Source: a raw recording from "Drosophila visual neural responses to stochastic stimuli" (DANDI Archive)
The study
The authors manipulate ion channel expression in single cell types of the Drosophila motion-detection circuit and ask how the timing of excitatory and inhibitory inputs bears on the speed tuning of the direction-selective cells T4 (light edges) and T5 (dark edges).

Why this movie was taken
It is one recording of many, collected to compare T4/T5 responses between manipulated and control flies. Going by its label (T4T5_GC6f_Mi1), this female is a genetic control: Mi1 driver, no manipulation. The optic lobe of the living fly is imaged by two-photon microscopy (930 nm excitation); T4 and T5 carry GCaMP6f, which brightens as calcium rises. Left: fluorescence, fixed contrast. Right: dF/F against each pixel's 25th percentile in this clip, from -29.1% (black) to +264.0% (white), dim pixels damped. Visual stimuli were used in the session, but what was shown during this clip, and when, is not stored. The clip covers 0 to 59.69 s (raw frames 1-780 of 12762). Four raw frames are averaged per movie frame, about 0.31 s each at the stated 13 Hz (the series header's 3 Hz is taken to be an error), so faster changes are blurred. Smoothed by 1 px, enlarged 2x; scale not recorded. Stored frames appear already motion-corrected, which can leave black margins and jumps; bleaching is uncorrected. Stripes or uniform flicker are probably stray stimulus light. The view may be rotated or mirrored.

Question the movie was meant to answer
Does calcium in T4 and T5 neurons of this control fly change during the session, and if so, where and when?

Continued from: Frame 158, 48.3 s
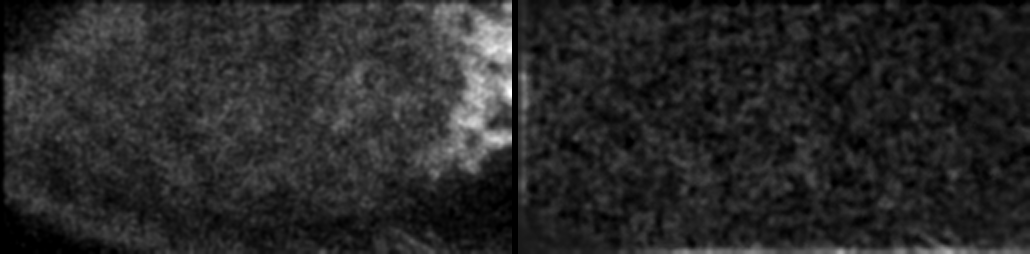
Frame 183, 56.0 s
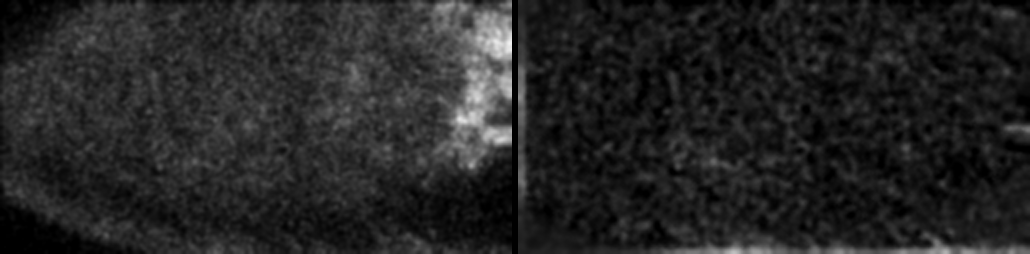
T4 and T5 rest for almost 8 s after the fourth response. No lasting or spreading GCaMP6f rise stands out from the speckle between 48.3 and 54.8 s, so the terminals have probably stayed repolarised with little calcium entering. At 56.0 s a short, faint band stands slightly above the speckle in mid-neuropil, toward the far margin. It may be the first calcium of a fifth response, but it is far weaker than earlier ones and appears in a single frame, so noise or a small depth change could also explain it.

The silence bears on timing. Alternating intervals of 12 and 8.6 s would have put an onset near 53 s, and a 3 s response would have been visible by 53.5 or 54.8 s. Simple alternation is therefore unlikely, although a 12 s interval remains possible.

The bright clumps stay largely steady, and the streaks growing at their edge and at the tissue border are probably movement.

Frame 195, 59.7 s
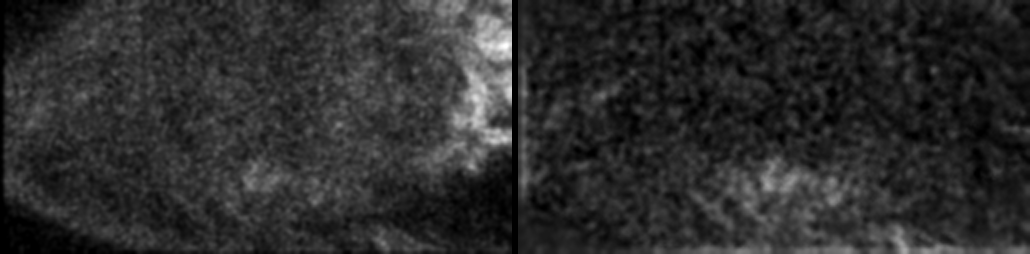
A fifth T4/T5 response begins just as the clip ends. The neuropil is near baseline at 59.1 s; at 59.4 s a patch of GCaMP6f signal appears beside the margin, and by 59.7 s a broad band with brighter spots, probably terminals, lies there, also visible in raw fluorescence. Calcium is probably entering many neighbouring terminals together. The clumps barely shift, so movement adds little.

The faint band at 56.0 s was gone by 56.3 s, so it was probably noise. Weak patches at the end away from the clumps at 57.8 s fade with the nearby margin, leaving movement or slight calcium possible.

The site closely matches the start of the first response, 48 s earlier, and background light jumps up as it did then, so this is probably the first bright edge again. Responses one, two and five fit a 12 s cycle, whereas three and four, entering from the opposite side, come about 3 s early. A regular series of edges, bright then dark in one direction and bright then dark in the opposite one, would give this timing, because the edges reach these receptive fields sooner from one side. The stimulus itself is not recorded.

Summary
T4 and T5 compute motion direction by comparing excitation and inhibition that arrive with different delays from neighbouring columns. In other work, Mi1 is the largest input to T4 (PMC5435463). In this movie the labelled processes, probably lobula plate terminals, were mostly silent, with five localised GCaMP6f rises beginning near 11.1, 23.4, 32.0, 44.3 and 59.4 s. The first four lasted about 3 s, and the clip cuts off the fifth. In each complete response the active zone swept steadily across the neuropil: away from the margin in the first two, toward it in the third and fourth. The third and fourth ended next to the margin, where the first and second had begun. Successive depolarisation of neighbouring terminals by a moving edge probably explains this. Background light rose with responses one, three and five and fell with two and four, so bright and dark edges probably alternated. The bright clumps showed no matching response. Movement blurred single frames but was far smaller than the travel of the active zones.

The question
Yes: calcium changes in T4/T5 processes, in brief local episodes and little between them. The movie answers whether, where and when clearly at the level of groups of processes. The near-baseline neuropil at 0.0 s, against the strong sites at 13.2 s and the compact cluster at 25.2 s, shows this best; 34.8 s shows the third response subsiding and 59.7 s the fifth beginning. Background light rises and falls at about the same times in four other control flies of the dataset, which supports a shared stimulus sequence. The answer is partial for mechanism: T4 and T5 are separated only by inference, layers are unresolved and the stimulus is not recorded. One control clip cannot test the effect of altering channels.

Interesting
The path reversed between responses two and three. I am confident of the reversal, and moderately confident that opposite edge directions caused it by exciting different subtypes in separate layers. Aligning the full recording to the stimulus record, or imaging subtype-specific drivers, would test it.

The margin band doubled its fluorescence in responses one and three (peaks at 12.6 and 33.8 s) but stayed near rest in two and four, and its active part moved in opposite directions the two times. The tissue held still during much of this, so I favour calcium over movement. T4 dendrites in medulla layer 10, driven only by bright edges, would fit, with the streaks as T4 axons. A similar band in another control fly also swept near 12 and 35 s, with no matching sweep near 24 or 46 s. Confidence is moderate; a T4-only driver or a structural marker would settle it.

A patch at the end away from the clumps was strongest in responses two and four. It could hold T5 dendrites in lobula layer 1. Confidence is moderate for the pattern, low for identity; volumetric imaging with a T5-only driver would tell.

